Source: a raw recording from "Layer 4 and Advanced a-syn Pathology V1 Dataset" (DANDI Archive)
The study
Alpha-synuclein preformed fibrils, which seed Lewy-like aggregates, were injected into mouse primary visual cortex (V1). Neuronal calcium was then imaged there in vivo, in layer 4 (Scnn1a-Cre:GCaMP8s mice, 3-6 months later) and at an advanced stage (Thy1-jRGECO1a mice, 11-13 months).

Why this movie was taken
It is one of many runs collected to follow V1 activity. Live Thy1-jRGECO1a mouse 1167, 12 months after injection; the file does not say whether it received fibrils or was a control. The run is labelled DG, read as drifting gratings; stimulus times are not stored. Two-photon imaging of jRGECO1a, a red calcium indicator in excitatory neurons, brighter when they fire; it does not label aggregates. Left: fluorescence, shown in grey. Right: dF/F in the same field against each pixel's 30th percentile in this clip, 0% black to +35% white; fine speckle is noise, embossed edges are tissue motion. The clip covers 59.6 s of a longer run (raw frames 377-976 of 1500, 10 Hz), 4 raw frames averaged into each, about 0.4 s apart. Frames were rigidly aligned and smoothed in time and space, so brief events are blurred. Bleaching is uncorrected. Spatial scale and orientation unknown.

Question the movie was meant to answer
Does neuronal calcium in this V1 field change during the visual stimulation run, and if so where and when?

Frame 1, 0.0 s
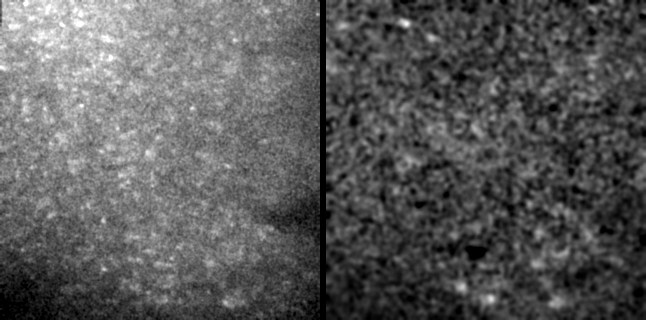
This is the visual cortex of a living mouse, where excitatory neurons carry jRGECO1a in their cell bodies and in the mesh of dendrites and axons (neuropil) between them. When a neuron fires, voltage-gated channels admit calcium, the indicator binds it and brightens within tens of milliseconds, then fades over several hundred as pumps clear the calcium. Many V1 neurons respond to gratings of a preferred orientation, so a drifting grating should recruit a scattered subset of cells, with the neuropil adding a more diffuse signal from summed local and incoming activity. Seeded alpha-synuclein could alter this by disturbing synapses or excitability, but this animal's treatment is unknown and aggregates are not visible here.

At this moment the diffuse signal is already raised, by about 9% over the whole field, and a few compact, probably soma-sized spots stand above it near two opposite margins. Active neuropil with a few firing cells would give this, but unbleached indicator also lifts the first frames, so the level alone does not prove firing. One bright elongated object sits below its own baseline, as a dark spot in dF/F. Resting fluorescence is uneven, and the dark notch at one edge is probably a blood vessel's shadow. The small bright puncta may be indicator trapped in lysosomes, as reported for jRGECO1a in V1 (PMC4846379), so brightness alone does not mean firing.

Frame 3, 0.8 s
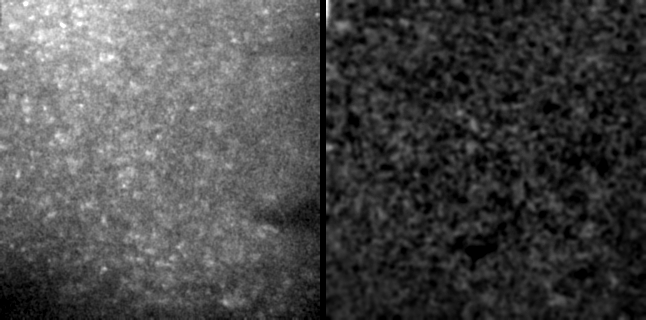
The network is settling toward baseline. The few cells that stood out near the two opposite margins lose most of their calcium signal within 0.8 s, with no clear new responder replacing them. The pair at one margin is still distinct at 0.4 s and nearly gone by 0.8 s, while the group opposite fades throughout. One of that group stays visible in the fluorescence view as its dF/F drops, so it has probably not left focus. This pace fits calcium being pumped out and buffered after a brief burst of spikes, with jRGECO1a releasing its calcium, although smoothing blurs the true decay.

The mid-field haze dims too, leaving a few faint spots. Declining neuropil activity could explain this, but the dimming spans the whole field and the speckle also shrinks, so a small tissue shift or smoothing at the clip's start may contribute. The possible ring-shaped cell does not persist, so it was probably noise. Nothing here looks like a grating onset.

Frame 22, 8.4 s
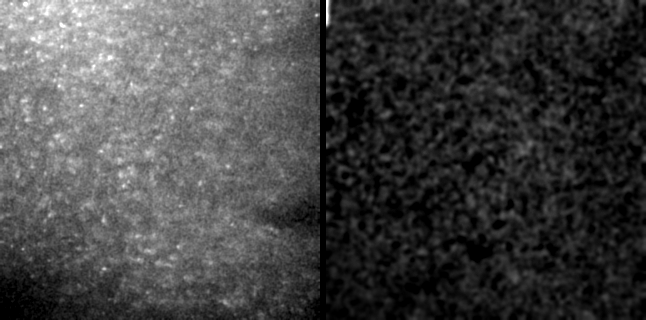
The network stays mostly free of active cells, and no set of neurons switches on together as a grating-tuned population would. What changes is the shared, diffuse signal, which rises and falls twice. It climbs to about 8% at 4.0 s, drops to about 3% by 4.8 s, returns to about 8% at 5.6-6.0 s, slightly more toward the middle, and is back to 4-5% by 7.2 s. Neuropil could do this if many dendrites and axons were briefly co-active; in mouse V1, neuropil signals are coherent over at least 200 micrometres and also respond to gratings (PMC5519560). The rises have no clear cell outlines, so a change in overall brightness remains possible, but the fixed puncta keep their arrangement, which makes a depth shift less likely.

A compact spot near one margin at 1.6-2.8 s may be a brief calcium transient in a single cell, but it does not persist. The bright elongated object stays below its own baseline throughout. With no stimulus times, this stretch cannot be read as failed visual responses or as pathology.

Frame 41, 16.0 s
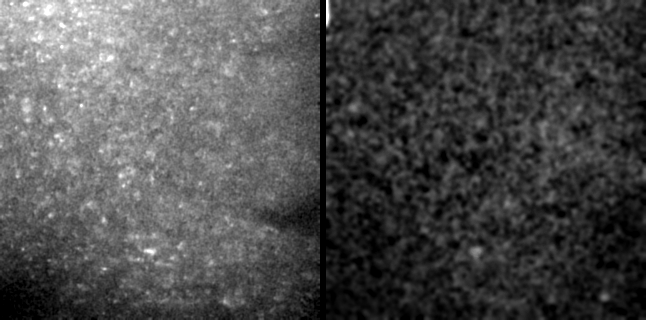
One neuron, or a stretch of its dendrite, now gives the clearest calcium event so far. At 8.4 to 9.6 s this compact structure sits below its own baseline. It is back near baseline at 10.8 s, flares at 12.0 s and is no longer distinct by 13.6 s, then rises again more weakly at 16.0 s. Its match to a bright, elongated object in the fluorescence view, while neighbours stay flat, favours a burst of spikes opening calcium channels over tissue motion, though a local depth shift is possible. The earlier dip suggests its 30th-percentile baseline already includes activity or a brighter focus.

Two fainter spots, near separate margins, appear at both 14.8 and 16.0 s and are probably weakly active cells. The diffuse signal drops at 10.8 and 14.8 s and is higher at 16.0 s, but such field-wide swings may be brightness or depth changes. Firing remains sparse and unsynchronised, so it cannot be tied to a grating.

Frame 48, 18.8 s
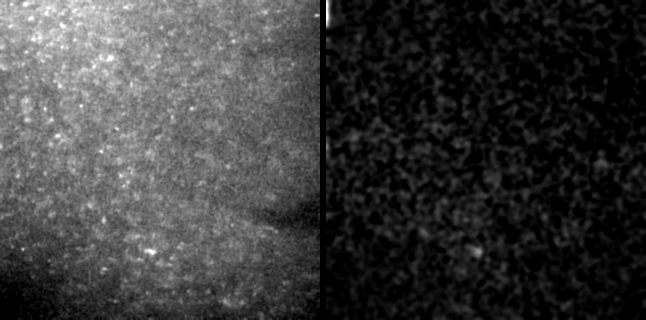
The same bright neuron or dendrite stays intermittently active while its surroundings go quiet. Its calcium signal strengthens from 16.0 s to 16.4-16.8 s, is gone by 17.6 s, and returns weakly at 18.4 and 18.8 s. Repeated short bursts of spikes, with calcium cleared between them, would explain this on-off pattern. Its signal changes outline at 18.8 s, but the thin processes and puncta lying next to it keep their brightness and place, so the whole tissue moving through focus is an unlikely cause.

A few faint spots near the opposite margin at 16.4-16.8 s, and the weakly active cell at another margin, fade by 17.6 s, consistent with small, brief transients.

The diffuse signal drops after 16.0 s, hovers, then drops again at 18.8 s, most deeply on the side away from the brightest tissue. Quieter neuropil or a brightness change could cause this. No grating-like recruitment appears.

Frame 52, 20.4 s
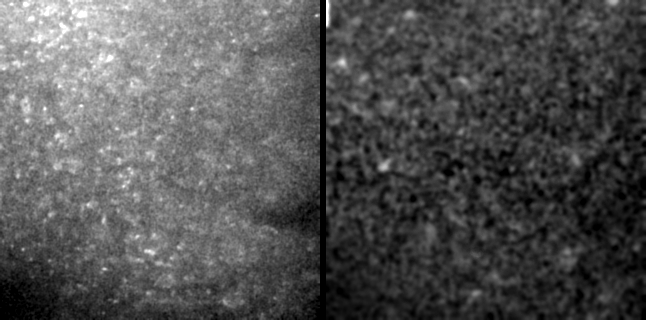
The diffuse signal swings from its lowest point so far to a clear field-wide rise, and several cells light up with it. It bottoms out at 19.2 s, barely recovers by 19.6 s, then climbs steeply at 20.0 s to about 7% at 20.4 s. Several compact spots emerge on the brighter side of the field: one is faintly present at 19.6 s, and two others strengthen from 20.0 to 20.4 s. Scattered neurons and their neuropil are probably starting to fire together, driven by a grating or by arousal, which raises V1 activity in other work.

The fixed puncta and the fine processes keep their places and relative brightness through the rise, so a depth shift is not a good explanation; a change in overall brightness could lift the haze but not single spots. The previously active bright object loses its signal between 18.8 and 20.0 s, just as the others gain theirs, so it is not following the shared drive. Its apparent shrinkage is what a dimmer object would show, not evidence of movement.

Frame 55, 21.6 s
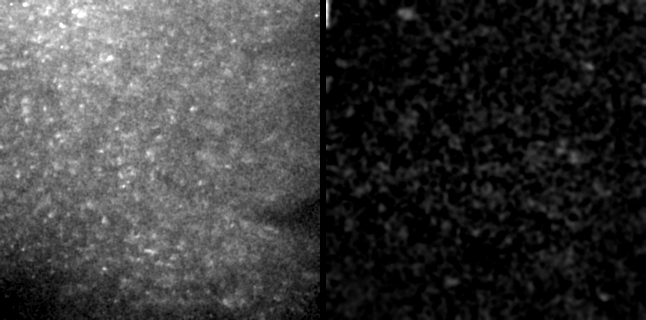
The field-wide rise peaks at about 20.8 s and then collapses, slowly to 21.2 s and steeply by 21.6 s, while individual bright spots follow different timings. The two compact spots on the brighter side hold to 20.8 s, dim by 21.2 s and are almost lost by 21.6 s. A small cluster on the side toward the presumed vessel instead strengthens at 20.8 s and lingers faintly at 21.6 s, and a spot near another margin also outlasts the diffuse signal. A uniform brightness change cannot explain this staggering; a few neurons or dendrites firing at slightly different times could, each clearing its calcium separately.

The steep diffuse drop spans the whole field. Nearly three quarters of the excess over the 19.2 s trough goes in 0.4 s, somewhat faster than the half-decay of about 390 ms reported for jRGECO1a in V1 after a stimulus ends (PMC4846379). Neuropil falling silent together would therefore have to stop abruptly, and a brightness change may add to it. Landmarks hold their positions, so a depth shift is less likely. The rise was brief, under 2 s, with no sustained recruitment of cells.

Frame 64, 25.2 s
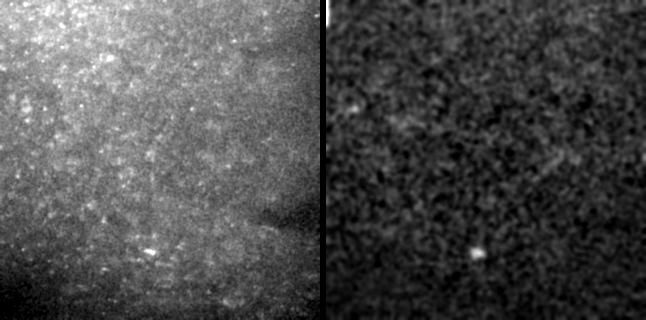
One bright neuron or dendrite, the object that flared earlier, switches back on and stays elevated while the tissue around it is quiet. Its signal reappears by 22.4 s, just after the diffuse signal reaches its floor, and strengthens through 24.8-25.2 s. Between 23.6 and 24.4 s it grows while the diffuse signal slips, which a change in overall brightness cannot do. A train of spikes that keeps admitting calcium before pumps clear it would explain nearly 3 s of elevation. The small structures beside it do not brighten with it, so refocusing of the tissue is unlikely.

Other cells fire near the diffuse floor too. A second spot, near the margin on the brighter side, appears by 22.8 s over one of a pair of soma-like bodies and lasts to the end. At least three more spots on the brighter side, nearer mid-field, are raised at about 22.8-24.0 s. The vessel-side cluster returns faintly and looks elongated at 25.2 s, perhaps a dendrite.

The diffuse signal recovers slowly, then faster after 24.4 s to a new peak near 25.2 s, about 4 s after the last one. Neuropil may be reactivating, but few cells join it, so grating-driven recruitment remains unproven.

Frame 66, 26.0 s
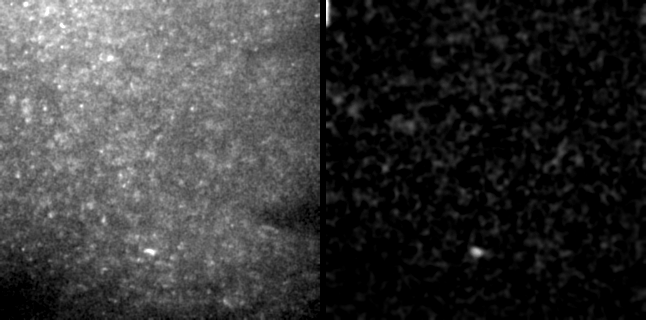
The bright neuron or dendrite keeps a raised calcium signal while the diffuse signal around it collapses again, in two steps to 25.6 s and 26.0 s. It still gains slightly at 25.6 s as its surroundings fall, then dims only modestly by 26.0 s, so continued spiking is probably replacing the calcium that pumps remove. Its shape and place, and those of the small structures beside it, barely change, which argues against a focus jump.

The weaker structures fade at different rates. The spot over the paired bodies near the margin dims to a faint patch, a broader soma-sized patch beside it lasts through all three moments, and the vessel-side structure weakens. A small spot that stands out only at 25.6 s is too brief to call a firing cell.

The diffuse recovery therefore peaked near 25.2 s and did not build into lasting recruitment of cells. Neuropil falling quiet fits so broad a drop, and a brightness change remains possible, but with the landmarks in place a depth shift is less likely.

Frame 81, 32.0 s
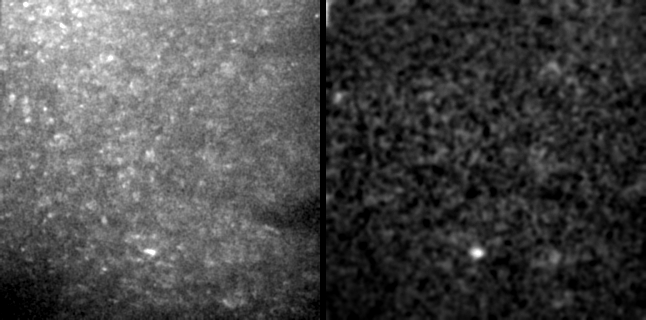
The bright neuron or dendrite fires in two separate bouts, each close to a rise of the diffuse signal but not locked to it. It is absent at 27.2 s, strong from 28.0 to 28.8 s, loses nearly half its signal by 29.2 s while the diffuse signal holds, and is gone by 30.0 s as the field nears its floor, reached at about 30.4 s. It returns strongly by 32.0 s. A body near the brighter-side margin also rises at 28.0-28.4 s but fades more slowly, and is still faint at 30.0 s. Separate bursts with separate calcium clearance explain these unequal decays; shared drive, visual or from arousal, could set their similar onsets. Tissue movement is a weaker explanation, because the fine structures beside the bright object stay unchanged as it swells and dims.

Other signals are less tied to this cycle. One small spot on the dimmer side appears by 27.6 s, persists faintly through 30.0 s and returns by 32.0 s as a broader patch over a soma-like body, probably a weakly active neuron. The vessel-side structure brightens at 28.0 s, then fades. The rise at 32.0 s is mostly diffuse, with few distinct cells, so grating-driven recruitment is still not shown.

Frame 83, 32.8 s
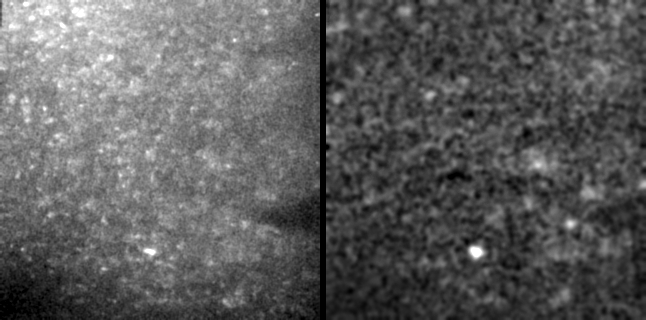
Several neurons or dendrites now join in while the diffuse signal climbs, a broader recruitment than the mostly diffuse rise at 32.0 s. A soma-sized or larger patch in mid-field, barely visible at 32.0 s, brightens at 32.4 s and narrows to a more compact spot by 32.8 s. Around the presumed vessel, two more spots grow from faint to distinct by 32.8 s over small bodies that also brighten in the fluorescence view, and another lights up at the nearby margin. On the brighter side, a compact spot peaks at 32.4 s and is already weakening. These staggered onsets fit calcium entering separate cells within a shared active period, driven by a grating or by arousal. The diffuse signal has now risen near 20.8, 25.2 and 28-29 s and again here, to more than 9%, a spacing of roughly 4 s that repeated stimulation could set.

The brain moves slightly at 32.4-32.8 s, leaving a fraction of a pixel uncorrected, but the puncta keep their arrangement, so movement may distort small spots without explaining the whole recruitment. The persistently bright object stays strong, near the top of the display range, which fits firing.

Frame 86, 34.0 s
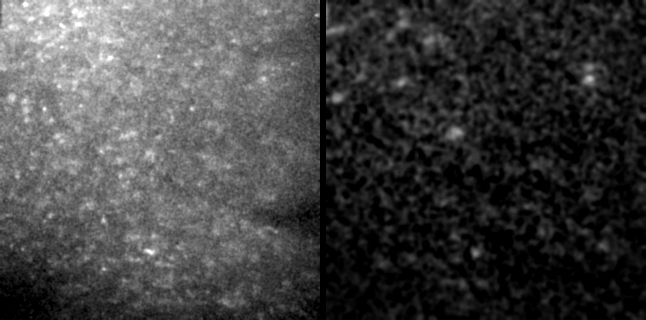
The shared active period ends, and one set of active structures gives way to another. The diffuse signal tops out near 33.2 s, about 4 s after its last peak, and falls steeply. The mid-field patch is already weaker at 33.2 s. The vessel-side spots and the bright neuron or dendrite hold until then, dim at 33.6 s and are almost lost by 34.0 s, as expected when firing stops and pumps clear the calcium.

Other signals rise or persist against that drop. A pair of spots on the dimmer side, away from the vessel, condenses from a hazy patch at 33.2 s. A soma-sized spot nearer mid-field becomes distinct at 33.6 s and persists, as does a weaker one on the brighter side. A field-wide brightness change cannot explain this exchange; different neurons firing in turn could. Slight movement accompanies it, and may sharpen some outlines, but the fine structures around the bright object stay put while it fades, so a shift to another depth is not needed. Such turn-taking is what differently tuned neurons might do as a stimulus changes, though without stimulus times grating-driven firing remains unproven.

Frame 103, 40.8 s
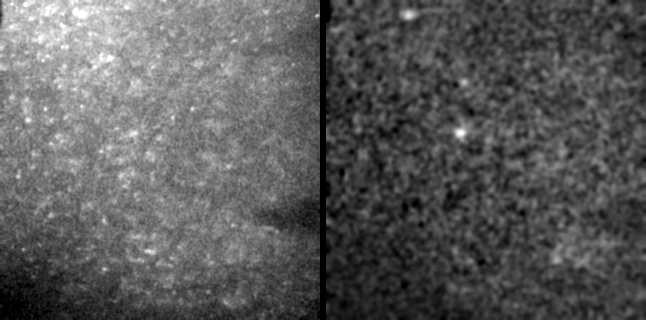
The bright neuron or dendrite and a mid-field neuron both fire out of step with the diffuse signal, which points to real activity in single cells. The bright object climbs from 35.2 s to a strong peak at 35.6-36.0 s while the diffuse signal sinks to its floor at 36.4 s. It rises again, more weakly, at 37.2-38.0 s and has gone by 38.8 s. The lockstep suggested at 32.0 s therefore did not last. A second cell, toward mid-field from it, is active at 37.6-38.4 s.

Near mid-field, a compact spot emerges at 39.6 s, doubles by 40.0 s and nears its peak at 40.4 s, very close to the soma-sized spot of 34.0 s and possibly the same neuron. Its surroundings are still at their floor at 40.0 s, so neither the diffuse rise nor a brightness change can have produced it. A body near the brighter margin follows a similar course, and a diffuse patch, perhaps neuropil, brightens near the presumed vessel.

The diffuse signal itself rises at 37.2-37.6 s, falls by 38.8 s and rises steeply to about 9% at 40.8 s, continuing its roughly 4-s spacing. Few cells join it, so a neuropil response to repeated stimulation fits better than recruitment of many neurons, but stimulus timing is unknown.

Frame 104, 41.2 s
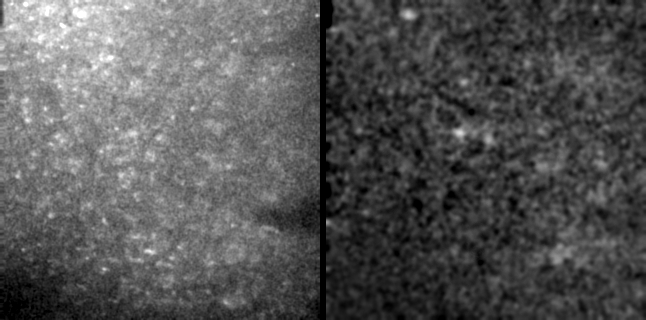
Activity near mid-field becomes less concentrated: the compact neuron of 40.8 s, already past its sharpest contrast at about 40.4 s, dims further while a weaker neighbour brightens beside it. Calcium being cleared from one cell as it enters another would explain this, and a field-wide brightness change could not, because the two move in opposite directions, although each changes by only a few percent. The body near the brighter margin also fades a little. The patch near the presumed vessel condenses into a more compact spot, and a fainter one brightens toward the dimmer side, so a few structures are still rising as the diffuse signal slips from about 9 to 8%.

The tissue moves sideways by a fraction of a pixel here, which may draw the thin dark streak near the active pair, but its landmarks show no change of depth. The diffuse rise is again brief and brings in few cells, more like shared neuropil input than firing of many neurons, and the earlier bright object stays silent.

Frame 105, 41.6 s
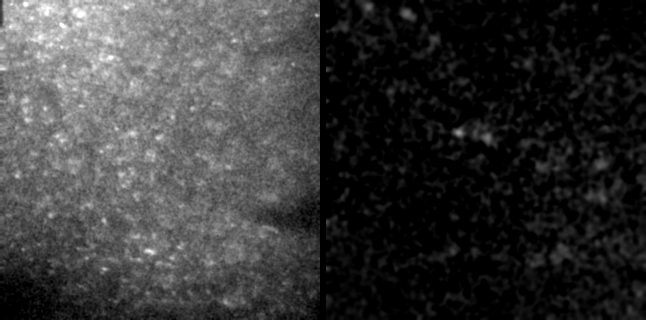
The shared, diffuse signal collapses across nearly the whole field within 0.4 s, while the two neighbouring neurons near mid-field keep raised calcium. Both dim by about as much as their surroundings and so keep nearly all of their excess over them; the first remains slightly the stronger. Continued spiking, or calcium not yet pumped out after a recent burst, would explain why they outlast the drop.

The body near the brighter-side margin also persists, with a fainter spot newly distinct beside it. Weak patches remain toward the vessel side.

Neuropil falling silent together fits a drop over the whole field. Most of the excess above the 40.0 s floor is lost in 0.4 s, faster than the half-decay of about 390 ms reported for jRGECO1a in V1 after a stimulus ends (PMC4846379), so a brightness change may contribute. Landmarks stay in place, making a depth shift less likely. As after earlier rises, a few scattered cells remain, without sustained recruitment of a population.

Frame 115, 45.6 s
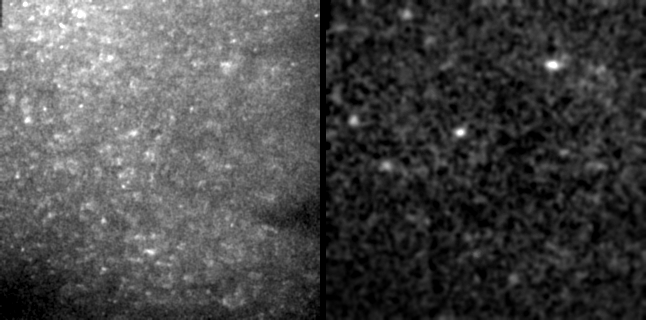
A neuron on the vessel side of mid-field switches on abruptly, one of the clearest candidates for a burst of spikes so far. Only a hazy patch at 43.6 s and indistinct at 44.8 s, it is clear at 45.2 s and strong by 45.6 s, and a soma-sized body brightens there in the fluorescence view while nearby puncta keep their places. Fast calcium entry explains this well.

The first of the mid-field pair fades completely by 42.8 s, then recovers unevenly to a strong signal by 45.6 s; its partner does not return. Near the brighter-side margin, the member of the paired bodies that was quiet at 22.8-26.0 s becomes active from about 42 s, strengthens from 44.4 s, peaks at 45.2 s and is already falling at 45.6 s while the diffuse signal still climbs. A cell inward of it is raised at 43.6-44.0 s and strongest at 45.6 s.

The persistently bright object reappears by 42.0 s at the diffuse floor, peaks at 43.6 s together with a small diffuse rise, is nearly gone by 44.8 s and takes no part in the larger rise that follows. Cells therefore join different diffuse rises, and some fire between them. This suits sparse, individually timed bursts over a shared neuropil signal; whether gratings set either remains unknown.

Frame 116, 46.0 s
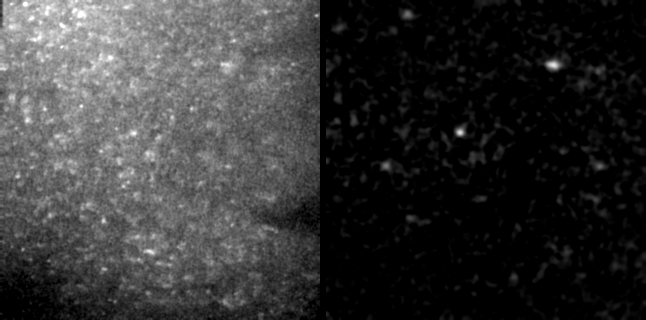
The vessel-side neuron and the first of the mid-field pair keep raised calcium while the shared, diffuse signal collapses around them within 0.4 s. Both dim but stay compact. Continued spiking, or calcium still being pumped out after their recent bursts, would explain this, though both were near the top of the display range at 45.6 s, so their true loss could be larger than it looks.

The other cells diverge. The paired-body cell near the brighter-side margin nearly vanishes, continuing a fall that began after 45.2 s, while the cell inward of it keeps more than half its signal. A spot at another margin of the brighter side nearly holds its contrast against the falling background, and a hazy patch on the vessel side becomes more compact, so these may still be active locally.

Neuropil quieting together fits a drop of about 6% in fluorescence over the whole field; it is fast for jRGECO1a, so a brightness change may add to it, but landmarks hold their places and a depth shift is less likely. The preceding rise leaves only scattered active cells, not a sustained population response.

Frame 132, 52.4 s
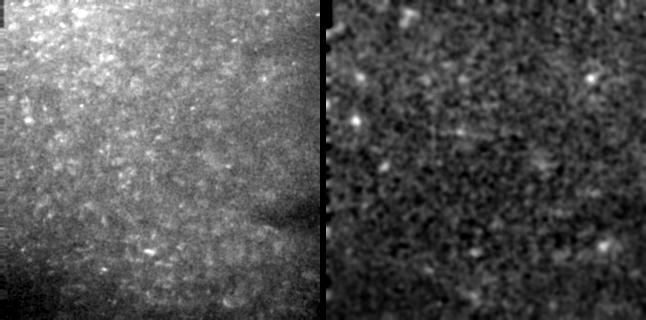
Firing passes between different small sets of neurons, then broadens. The two neurons that outlasted the 46.0 s collapse have cleared by 47.2 s, when the paired-body cell near the brighter-side margin stands out almost alone against the diffuse floor, presumably from a separate burst of spikes. It flares again at 49.2-50.0 s. The vessel-side neuron returns at 48.0-48.4 s, with the diffuse signal, and is only weakly present at 49.2 s. A body at the brighter margin is active at 48.4-49.2 s. The persistently bright object is distinct at 48.0-48.4 s and strongest at 50.8 s, during one of several small diffuse rises.

From 52.0 to 52.4 s the diffuse signal rises strongly and many cells join it. The paired-body cell flares again, the cell inward of it returns, and spots appear beside the presumed vessel, on the dimmer side away from it and near the brighter margin. This could be recruitment by arousal or a grating. The aligned field's edge has turned ragged and straight streaks cross the faint mid-field cell, so movement is probably distorting some outlines. The earlier vessel-side neuron does not stand out from its surroundings this time, so the same group is not simply repeating.

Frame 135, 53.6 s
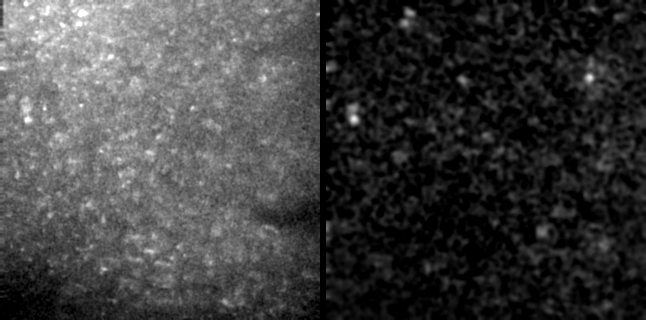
The broadest recruitment so far peaks at about 52.8 s and then breaks up cell by cell. About ten compact spots stand out then, spread over the whole field, as the diffuse signal reaches about 8%. They do not end together. The cell inward of the paired bodies and the faint mid-field cell peak at about 52.8 s and have almost gone by 53.6 s. A neighbour farther into mid-field holds through 53.2 s, and a bright cell on the dimmer side outlasts the drop. The paired bodies near the brighter-side margin also keep raised calcium: the second body is a faint cap at 52.8 s, gains by 53.2 s as the diffuse signal slips, and is a distinct neighbour at 53.6 s, when much of the field has gone dark.

Staggered bursts in separate neurons, each clearing its own calcium, fit this better than a brightness change, which would move them together. The ragged field edge shows that the brain moved here, so some outlines may be distorted, but the persistently bright object fades on its own while its fine neighbours stay, which needs no depth shift. The event lasts under 2 s. A stimulus or a moment of arousal and movement could have triggered it.

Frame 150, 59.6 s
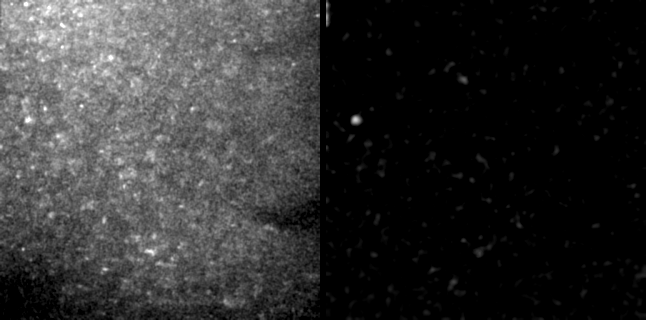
One neuron of the pair near the brighter-side margin is now the main lasting signal. It flares to its strongest by 54.4-54.8 s as its partner and the other spots fade, and declines through 56.4 s against a very dark field. It picks up slightly at 56.8-57.2 s, is barely visible at 58.0 s and recovers to a strong signal at 58.8-59.2 s. The diffuse signal returns only briefly, peaking at 57.2 s and collapsing by 58.0 s, so field-wide brightness cannot explain this cell. A burst, calcium clearance and a second burst would. Nearby puncta hold their places, which favours firing over refocusing.

The persistently bright object is weak at 56.8-57.2 s, then flares clearly at 58.8 s and fades by 59.6 s, again at the diffuse floor and alongside the paired-body cell. The mid-field cell seen at 53.6 s faintly reappears at the end.

Across this clip, single cells give scattered, brief transients of their own, while the diffuse signal repeats. Its larger rises, including those near 20.8, 25.2, 29, 33.2, 37.6, 40.8, 45.6, 52.8 and 57.2 s, fit a period of about 4 s that keeps its phase. That regularity suggests neuropil driven by the stimulation cycle. Without stimulus times, no cell can be assigned to a grating, and nothing here can be assigned to pathology.

